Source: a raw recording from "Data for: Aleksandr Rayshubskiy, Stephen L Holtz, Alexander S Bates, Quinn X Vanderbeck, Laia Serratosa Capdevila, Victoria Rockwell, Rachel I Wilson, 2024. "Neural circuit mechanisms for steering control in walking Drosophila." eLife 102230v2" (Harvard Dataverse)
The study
The authors study neural circuits for steering in walking Drosophila. This part of the deposit holds 177 two-photon trials of the central complex, from four experimental and four control flies.

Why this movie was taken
It is one trial of that set, experimental fly 19, not chosen for its content. File labels suggest GCaMP6f (calcium indicator) in E-PG compass neurons and the ATP-gated channel P2X2 in P-EN1 neurons, so that puffs, presumably of ATP, would activate P-EN1; controls lack the P-EN1 driver. All this is inferred. Top: green is the inferred GCaMP6f channel, magenta the red detector (source unknown). Bottom: green dF/F of the same field, black-red-yellow-white for 0 to 2.1, relative to each pixel's 20th percentile. 250 frames, 0.2421 s each, cover 60.5 s. Inferred puffs at 28.8, 49.9 and 60.2 s; substance, dose and site are not recorded. Each frame averages 3 volumes of 16 planes, so depths overlap. The neuropil is not named; scale and orientation are unknown. Images are smoothed and not motion-corrected, so brain movement can alter dF/F. Walking is not shown.

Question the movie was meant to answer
How is calcium activity in the inferred E-PG neurons distributed over time, and does it differ around the puffs?

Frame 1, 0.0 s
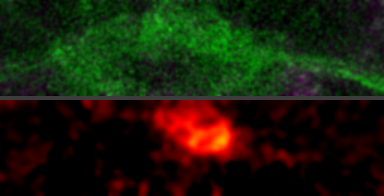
The fly's compass probably signals a single heading here: one sector of the arched neuropil, just to one side of its crest, holds raised calcium while the rest stays near its own low level. The labelled cells are inferred to be E-PG neurons, whose GCaMP6f brightens as calcium rises with activity. In other work, E-PG dendrites tile the ellipsoid body, and local excitation with broad inhibition sustains one "bump" of activity that tracks heading. E-PGs are thought to excite P-EN neurons in the protocerebral bridge, and P-ENs project back to the ellipsoid body shifted by about one sector, so unequal left and right P-EN activity during turns moves the bump (PMC5440168).

The experiment apparently puts P2X2 in P-EN1, so that ATP could drive these cells and displace the bump without a turn; the first inferred puff is almost 29 s away.

GCaMP6f fluorescence fills the whole arch and a thin process leaving one flank, yet dF/F reaches roughly 1 to 1.4 only in this sector, so the pattern reflects activity more than indicator abundance. One bump rather than a pair suggests ellipsoid body over bridge, but the crop and overlapping depths leave this open. Because each pixel's baseline comes from its own low values, this sector must be dimmer at other times. One frame cannot show whether the bump is moving.

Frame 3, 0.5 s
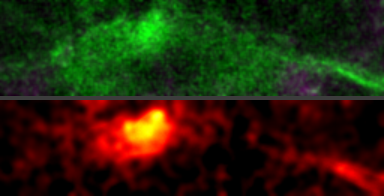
The compass bump is moving. In half a second the calcium peak crosses the crest of the arch to its other side, by about a quarter of the arch's width. Midway, a broader, weaker band spans both positions; then the old sector falls near baseline while the new one climbs to roughly 1.6 to 2. The arch's outline stays put, so brain movement alone cannot explain this handover.

Newly excited E-PG neurons probably recruit inhibition that silences the previous ones. The band could be a bump in transit, or lingering GCaMP6f signal averaged with new activity. With no puff due for 28 s, the drive is presumably the fly's own, perhaps a turn relayed through unequal P-EN activity, though walking is not shown.

The thin process on the far flank also brightens over both steps. It may carry neurites of the newly active cells, but a small focus shift could brighten so fine a structure.

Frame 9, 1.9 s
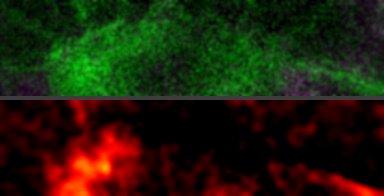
The compass bump swells, nearly collapses, then re-forms farther from the crest, continuing in the direction it had been moving. At 0.7 s E-PG calcium peaks near 2 and spreads toward the flank, so neighbouring sectors are briefly active together. It then falls steeply between 1.0 and 1.2 s and is almost gone by 1.7 s, when a faint patch appears lower on the flank. By 1.9 s that patch reaches roughly 1 to 1.4 and runs into the edge of the crop.

This looks less like smooth sliding than a loss and regrowth of activity. In other work, bump amplitude falls when flies stand still, so a pause followed by renewed turning is one guess. A bump passing through poorly sampled depths could also look like this.

The far process dims and recovers along with the bump, wherever the bump sits, which weakens my suggestion that it serves one sector. At 1.9 s, though, it is blurred and the arch has shifted slightly, so movement may contribute.

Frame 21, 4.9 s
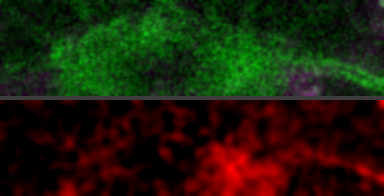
The compass signal on the flank fades, stays weak for about two seconds, then re-forms on the opposite flank. E-PG calcium drops by roughly half by 2.4 s and to a faint patch by 2.9 s. It dims largely in place, suggesting those neurons stop firing and GCaMP6f decays, rather than the bump sliding away. A weak patch flickers on the far flank at 3.4 and 4.4 s, and by 4.9 s a broad bump stands there at about 0.7, with GCaMP6f fluorescence also raised.

If this is the ellipsoid body, the bump may have travelled round the ring's cropped part. Alternatively, it weakened and another sector won the competition, perhaps as the fly resumed turning. No puff has occurred, so such jumps belong to the baseline.

The far process flares at 3.9 s without any clear bump, while edges near the crop also brighten. Its apparent link to bump strength therefore looks wrong; brain movement is likelier.

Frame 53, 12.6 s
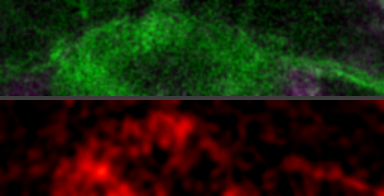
The compass bump sweeps twice up the process-bearing flank to the crest without any puff. E-PG calcium on that flank first fades by 6.1 s into weak activity along the crest. At 7.0 to 7.5 s patches of roughly 1 stand at the feet of both flanks, with weaker signal between them along the crop edge. In an ellipsoid body, one broad bump centred in the hidden part of the ring could light both ends this way; a pair of bridge bumps remains possible, so my single-bump argument is weaker.

After a lull at 8.7 s, a bump of about 1.8 forms low on the process-bearing flank by 9.2 s and climbs through neighbouring sectors toward the crest by 10.0 s. A patch then lights the foot of the opposite flank, and by 10.7 s the process-bearing flank is active again. There E-PG calcium reaches about 2.1 at 10.9 to 11.2 s, the strongest yet, with GCaMP6f fluorescence clearly raised, before climbing to the crest by 11.9 s. By 12.6 s only about 0.6 to 0.8 remains, on the crest and opposite flank.

The brain moves at 10.0 and 11.4 to 11.7 s, but the strongest frames are steady. Two sweeps in one direction, with activity near the hidden part between them, fit a bump carried round the ring by unequal P-EN activity in a sustained turn, though repeated restarting of one sector is possible.

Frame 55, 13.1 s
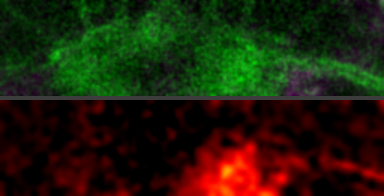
The compass abandons the crest and the flank opposite the process, and a strong bump forms on the process-bearing flank almost at once. By 12.9 s, E-PG calcium is weak and scattered, with no clear winner. One frame later it reaches roughly 1 to 1.2 low on the process-bearing flank, while the crest and opposite flank fall close to baseline. GCaMP6f fluorescence rises there too, and the nearby process changes little, so firing explains this better than brain movement.

The new bump builds within about a quarter second, with no peak crossing the crest on the way. It is broad and cut by the crop edge, so it may have arrived through the hidden part of a ring. Alternatively, as the old activity weakened, inhibition relaxed and local excitation let a new sector win. Such swings, still more than 15 s before the first puff, mean that a single relocation afterwards would be weak evidence for P-EN1 activation.

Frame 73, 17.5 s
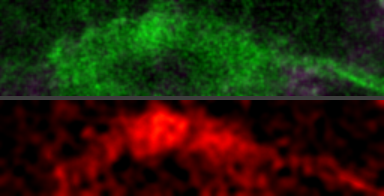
The compass bump pulses on the process-bearing flank, then climbs weakly toward the crest. E-PG calcium low on that flank reaches about 2 at 13.4 s, shifts up the flank as it halves by 13.9 s, and re-forms at about 1.5 by 14.3 s. So these neurons do not hold a steady level; mutual excitation may revive the sector, or the bump may return to it through the hidden part of a ring.

By 15.3 s activity has more than halved, leaving a dim band that reaches toward the crest. At 15.8 s a band of about 1 lies between the upper flank and the crest, and at 16.0 s it splits into weak patches there. This climb passes through the sectors between, which fits a bump moved by unequal P-EN activity during a turn.

The crest does not keep it. Activity fades by 16.5 s, and at 17.3 s separate patches of about 0.7 stand at the crest and low on the process-bearing flank before the crest leads at 17.5 s with about 0.8, with GCaMP6f fluorescence raised there too and a weaker shoulder down the flank. That last step looks more like competition between weak sectors than steady travel. The process flare at 16.8 s accompanies brain movement, so that step is unreliable. No puff has occurred.

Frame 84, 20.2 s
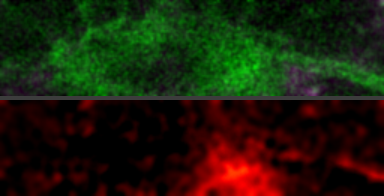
The compass bump strengthens briefly just past the crest, collapses into about a second and a half of weak activity, then rebuilds low on the process-bearing flank. E-PG calcium reaches about 1.0 at 17.7 s on the side of the crest away from the process. It then falls to a faint trace by 18.5 s, with a weak tail toward the opposite flank, so these neurons probably fire less while the remaining GCaMP6f signal decays. Weak patches then appear on the upper process-bearing flank at 19.0 s and lower down at 19.2 s, but they fade again by 19.4 to 19.7 s, too close to flicker to prove a faint bump travelling downward.

By 20.2 s this flank reaches about 0.8 to 0.9, with GCaMP6f fluorescence raised too, while the crest and opposite flank sit closer to baseline than a second earlier. That contrast fits local excitation and broad inhibition restoring a single winner. Collapse before relocation now recurs, perhaps as the fly pauses and resumes walking, all before any puff.

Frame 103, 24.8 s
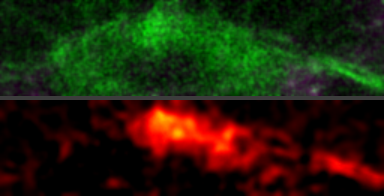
The compass bump repeatedly forms low on the process-bearing flank, climbs toward the crest and fades, in three rounds within about four seconds. E-PG calcium spreads up that flank by 20.7 to 20.9 s and is nearly gone at 21.1 s. It re-forms low at about 1.6 by 21.6 s, spreads upward, and falls to about 0.6 by 22.4 s. It then returns to almost the same low sector, reaching about 1.9 at 23.1 s, so my link between collapse and relocation is too strong.

This third bump climbs to the crest by 23.6 s, slips back for a frame, and leads at the crest with about 1.2 by 24.8 s, with GCaMP6f fluorescence raised there and the lower flank dim. The sectors between stay active during the climb, which fits a bump pushed along by unequal P-EN input, probably in a turn.

Faint activity near the crop edge at 21.1 and 22.6 s leaves two readings of the returns. The bump may be carried round the hidden part of a ring in one direction by a sustained turn, or the circuit may restart the same heading after a lapse, through residual firing or renewed visual input. Brain movement is slight here. The first puff is still four seconds away.

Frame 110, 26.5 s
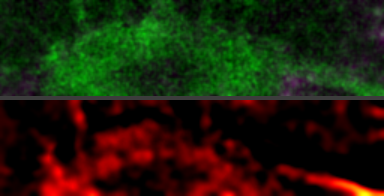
The compass bump wavers between the crest and the process-bearing flank, then fades. E-PG calcium at the crest drops from about 1.2 to well under half in one frame. The remaining, weaker activity sits down the flank at 25.3 s, before a bump of about 1.1 returns across the upper flank and crest by 25.8 s. Its peak settles at the crest at 26.0 s and weakens there by 26.2 s. Neighbouring sectors share this activity throughout, so small opposing turns could rock the bump through alternating P-EN imbalance. The abrupt loss and recovery at the crest could also include a focus shift. The sustained turn I suggested for the earlier climbs does not visibly continue, since the bump slips back almost at once.

At 26.5 s no sector clearly wins. The flank opposite the process rises to about 0.6, with raised GCaMP6f fluorescence, so a new bump may be starting there. However, the process is displaced and the arch blurred, so brain movement makes this frame unreliable. No puff has occurred.

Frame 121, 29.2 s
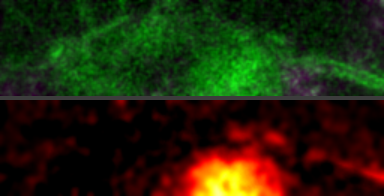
A strong compass bump forms low on the process-bearing flank within half a second of the first inferred puff. Beforehand, E-PG calcium is weak: about 0.7 to 0.8 lingers on the opposite flank until 27.5 s, with the brain back in place, so that activity was real but never grew. It also appears at the crest at 27.7 s and reaches the process-bearing flank at about 0.5 by 28.7 s.

Between 28.7 and 29.2 s, activity on the process-bearing flank climbs to about 1.6 to 1.9, mostly in the last quarter second, with GCaMP6f fluorescence clearly raised, while the other sectors fall close to baseline. If ATP opened P2X2, P-EN1 cells could have excited these E-PGs, whose recruited inhibition would then silence the rest. The single location need not mean that only a few P-EN1 columns were reached, because broad inhibition could leave one winner even under wider drive.

However, weak activity had already shifted here before the puff, and a similar bump formed spontaneously at 13.1 s. The puff may have amplified an ongoing shift, or simply coincided with it. The arch barely moves, so brain movement cannot easily explain so large a rise.

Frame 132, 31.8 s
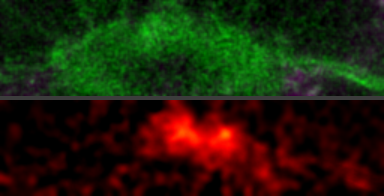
The compass bump now surges beyond anything noted before the puff, then climbs the process-bearing flank as it weakens. E-PG calcium low on this flank exceeds the 2.1 display limit by 29.6 s and still does at 30.1 s, while the opposite flank stays near baseline, as strong recruited inhibition would predict. From 30.6 to 31.3 s the bump moves up the flank through neighbouring sectors, falling from nearly 2 to about 1.2 to 1.5. By 31.8 s only 0.7 to 1.0 remains, across the upper flank and crest.

A surge within a second of the puff makes a puff response likelier, and shifted P-EN projections could then push the bump along. It does not single out P-EN1, though: in a trial from a fly inferred to lack the P-EN1 driver, E-PG calcium also rose strongly within about 2.5 s of seven of nine puffs. Leaky P2X2, or a turn startled by the puff, could act without that driver. Fading ATP might explain the decline, but a vigorous turn could produce both, and similar climbs preceded the puff.

The process brightens, holds its position and dims with the bump, so attributing its flares mainly to movement looks too strong; here it probably carries calcium in active neurites.

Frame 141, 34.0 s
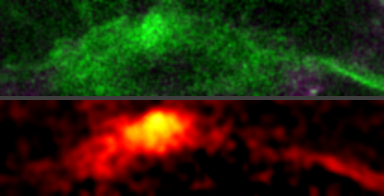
The compass bump fades to a weak, broad state, then rebuilds at the crest and advances toward the flank opposite the process. E-PG calcium drops from about 0.9 to 0.4 to 0.5 between 32.1 and 33.3 s, and no sector clearly wins. A weak patch low on the opposite flank at 33.0 s has mostly gone one frame later. By 33.5 s the crest reaches about 1.4, and by 34.0 s the peak has shifted across it, with a shoulder down the opposite flank and the process-bearing flank near baseline. GCaMP6f fluorescence rises at the crest, supporting real firing.

Local excitation probably amplified surviving crest activity, and P-EN imbalance may have moved it, perhaps as the fly resumed turning. Coming about 5 s after the puff, this resembles earlier spontaneous recoveries; lingering ATP cannot be excluded.

The process brightens while the adjacent flank is quiet, and also at 32.1 s when the bump is modest, so it reports neither that flank nor bump strength reliably.

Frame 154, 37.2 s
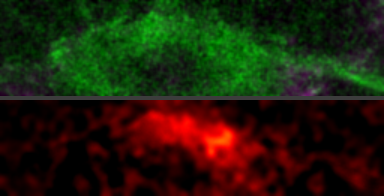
The compass bump holds at the crest for about two seconds, then weakens and shifts toward the process-bearing flank, reversing the advance I noted at 34.0 s. The shoulder on the opposite flank shrinks at 34.5 s and is nearly gone by 35.0 s, when a small lobe appears on the process-bearing side. E-PG calcium at the crest dips at 35.5 s and recovers to about 1.4 at 36.2 s, so mutual excitation probably sustains the same sector through a brief lapse. It then roughly halves by 36.7 s, leaving activity shared between the crest and the upper process-bearing flank, and by 37.2 s the flank leads at about 0.9.

Because the neighbouring sectors overlap in activity, P-EN imbalance during a slow turn could have moved the bump; uneven fading at the crest could also shift its peak. The process dims as activity approaches its flank, although its blurring suggests movement contributes. Eight seconds after the puff, this resembles the spontaneous drifts before it.

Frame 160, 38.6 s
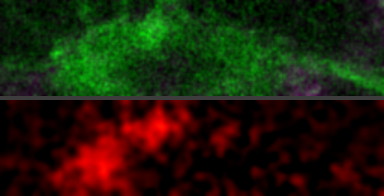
The compass activity swings back from the process-bearing flank and splits between the crest and the opposite flank, with no stable winner. E-PG calcium on the process-bearing flank falls close to baseline by 37.7 s, while the crest persists and a patch of about 0.6 to 0.7 appears low on the opposite flank. That patch fades by 38.1 s and regrows by 38.6 s, between which the crest briefly reaches about 1. GCaMP6f fluorescence on the opposite flank is raised at both appearances, supporting real firing.

The slow turn I suggested at 37.2 s therefore reversed within half a second, or was only uneven fading. With activity this weak, inhibition is probably too slight to silence either group, so two sectors compete. Alternatively, one broad bump spans both and is sampled unevenly across depths, or GCaMP6f decay blurs a bump rocking between them. This comes about 9 s after the puff and 11 s before the next, so it is probably spontaneous.

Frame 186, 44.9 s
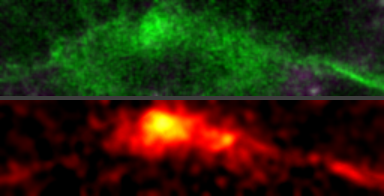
The compass bump alternates between the crest and the opposite flank before a stronger bump forms at the crest. By 39.6 s crest E-PG calcium reaches about 1.1 to 1.2, so the uncertain state at 38.6 s gave way to one winner, as local excitation plus broad inhibition would predict. By 40.3 s activity spreads down the upper opposite flank, then retreats to the crest by 40.8 s with a weak shoulder toward the process-bearing flank.

The bump then leaves the crest. Brain movement makes 41.6 to 41.8 s unreliable, but the arch is back in place by 42.0 s, and a clear bump on the opposite flank reaches about 1.5 at 42.3 s, with GCaMP6f fluorescence raised there and the crest nearly silent. It spans both sectors at 42.8 s, peaks on the upper opposite flank again at 43.3 s, and returns to the crest by 44.0 s. Neighbouring sectors share activity during the return, so small opposing turns could rock the bump through P-EN imbalance.

By 44.9 s the crest reaches about 1.5 to 1.7, with a band extending onto the upper process-bearing flank and the opposite flank near baseline. Stronger P-EN drive in a renewed turn could explain this, though walking is unseen. The next puff is five seconds away, so rapid strengthening alone cannot identify a puff response.

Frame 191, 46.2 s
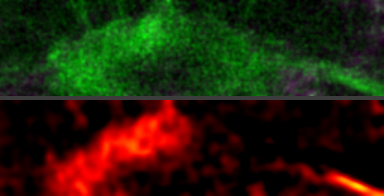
The compass bump gives up its brief peak at the crest and spreads into the flank opposite the process. Crest E-PG calcium falls from about 1.5 to roughly 0.9 by 45.7 s, largely in place, so these neurons probably fire less while GCaMP6f signal decays. Weak activity meanwhile extends down the process-bearing flank, but it never grows into a bump. By 45.9 s it has nearly gone and the opposite flank lights up. By 46.2 s a continuous band of about 0.7 to 0.9 runs from the crest down that flank to the crop edge, with GCaMP6f fluorescence raised there too.

P-EN imbalance in a turn could be pulling the bump that way, with lingering crest signal stretching it into a band. Alternatively, weakened inhibition lets many sectors share activity. The strong drive I suggested at 44.9 s was, at most, short-lived.

The process flares beside a silent flank while blurred and displaced, so movement probably contributes. The next puff is almost four seconds away.

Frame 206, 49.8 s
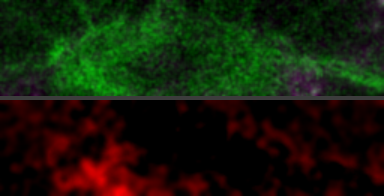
The compass bump leaves the crest for the opposite flank and weakens there just before the second puff, due about 0.1 s later. E-PG calcium at the crest fades by 47.4 s, leaving about 0.6 to 0.8 on that flank. At 48.1 s a band spanning the upper flank and the near side of the crest reaches about 1.2. One frame later the peak lies lower on the flank at about 1.4, with the crest nearly silent, before it drops below 1 by 48.6 s. A weaker band returns higher on the flank by 49.1 s, but by 49.8 s only about 0.5 remains low down, at the crop edge.

Local excitation probably revives these neighbouring sectors but cannot sustain them, perhaps because the fly is walking little. The steady pull by P-EN imbalance I suggested at 46.2 s now looks doubtful, since the band retreated and regrew. The arch holds its position from 48.1 s, so these pulses are unlikely to come from brain movement.

Activity before the first puff had reached the process-bearing flank. A rise there now would favour drive from particular P-EN1 columns over amplification of the existing bump.

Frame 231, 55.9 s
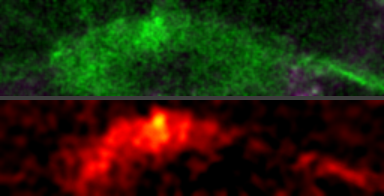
Within about a second of the second inferred puff, the compass bump swings from the opposite flank through the usually hidden part of the neuropil to the foot of the process-bearing flank. E-PG calcium is about 1 on the opposite flank at 50.1 s. By 50.8 s it forms a band near 1.8 along the crop edge, with GCaMP6f fluorescence closing the arch into a ring while the crest stays silent, and by 51.3 s its peak reaches the 2.1 limit low on the process-bearing side. The ring strongly supports ellipsoid body over bridge, and the arch barely moves.

The bump then turns back. It weakens into two patches at 51.8 s, perhaps one bump cut by the crop, gathers low on the opposite flank by 52.7 s, and exceeds 2.1 there from 53.2 to 53.9 s. It falls below half by 54.9 s, and the crest and upper flank are active by 55.9 s.

The first puff was also followed within about a second by a surge low on the process-bearing flank, and its later climb runs in the same rotational sense as this first swing. P2X2-driven P-EN1 cells could have pulled the bump both times, so my test for particular P-EN1 columns is partly met. A puff-evoked turn would look the same, and the larger surge, on the opposite flank, comes almost four seconds later with the bump running the other way, perhaps in a turn.

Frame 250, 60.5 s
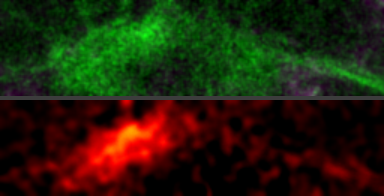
The compass holds its bump around the crest and adjoining opposite flank for about four seconds, but its strength swings widely. E-PG calcium leaves the lower flank by 56.6 s, pulses to about 1.8 at 57.6 s and 1.7 at 59.0 s, and falls to about half that by 59.8 s. Recurrent excitation probably preserves this sector while the overall drive varies, perhaps with walking.

By 60.5 s, no more than 0.3 s after the third inferred puff, activity reaches about 1.1 and extends down the opposite flank as the crest weakens. P2X2-driven P-EN1 cells could be starting to push it that way, but a smaller shift and recovery occurred without a puff at 57.3 s. The arch is steady in this last frame, so movement is an unlikely cause, but the recording ends before a response could develop.

Across the trial, the bump roams and pulses spontaneously. Within about 1.5 s of each of the first two puffs, E-PG calcium surged low on the process-bearing side, though the same flank reached a similar level without a puff at 11.2 s, and a still larger surge than the second puff's came later on the opposite flank. This trial therefore suggests a puff effect without establishing that P-EN1 carries it; repeated trials and driverless controls are needed.

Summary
The labelled neurons are probably E-PG compass cells in the ellipsoid body, the reading favoured when activity closed the arch into a ring at 50.8 s. In other work, local excitation and broad inhibition sustain one bump of activity, and unequal P-EN input moves it as the fly turns (PMC5440168). Here E-PG calcium usually peaked in one sector, but the bump roamed without puffs. It crossed the crest by 0.5 s, then repeatedly formed low on the process-bearing flank and climbed toward the crest (9.0–10.0, 10.9–11.9 and 23.1–24.8 s). Between such episodes it often faded. After the first puff it surged on the process-bearing flank (29.2 s), exceeded 2.1 dF/F by 29.6 s, then climbed toward the crest. Activity later weakened and split (38.6 s) and alternated between the crest and opposite flank (42.3–44.0 s). After the second puff it swung through the cropped edge to the foot of the process-bearing flank (51.3 s), turned back, and surged on the opposite flank (53.2–53.9 s). At 60.5 s it spanned the crest and that flank.

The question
This movie answers partly. The distribution over time is clear: mostly one localized bump that changes position and strength, with weak or split intervals (0.0, 13.1, 38.6 s). Activity does differ just after the first two puffs: within about 1.5 s of each, E-PG calcium rose to the display limit low on the process-bearing side (29.6–30.1 and 51.3 s). The first surge exceeded all earlier ones, but the second only matched a spontaneous one at 11.2 s, and weak activity had already reached that flank before the first puff. The 53.2–53.9 s surge came later, on the other flank. The third puff leaves no more than 0.3 s of recording. A P-EN1 cause is not established. In one trial from a fly inferred to lack the P-EN1 driver, E-PG calcium also rose strongly within about 2.5 s of seven of nine puffs, so leaky P2X2 or a puff-evoked turn could contribute. Walking is unseen, and brain movement is uncorrected, though slight during both surges.

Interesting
1. Before the first puff, the bump climbed the process-bearing flank again and again, always in the same direction, and reappeared at the bottom (9.2, 10.9, 13.1, 21.6, 23.1 s). The compass may be rotating through the hidden part of the ring in sustained turns, so the apparent jump at 13.1 s may not be a jump. Confidence is moderate in the climbs and low in the rotation, because part of the ring is cropped. Faster imaging of the whole ring with walking and visual input recorded would test this.

2. After both puffs, activity surged low on the process-bearing side, although it started from weak activity there once and from the opposite flank the other time. The puff may draw the bump toward one place rather than amplify whatever is active. Confidence is low, with two puffs here and similar rises in the control trial. Comparing landing sector and delay across many puffs, with and without the driver and with walking recorded, would separate P-EN1 drive from leak or startle.

3. Strong activity left other sectors near baseline (29.2 s), whereas weak activity occupied two patches (38.6 s). Inhibition may need sufficient E-PG drive to enforce one winner. Confidence is low, since depth averaging and GCaMP6f decay can split or blend bumps. Relating bump strength to patch number across motion-corrected trials, then weakening ring-neuron or Δ7 inhibition, would test it.

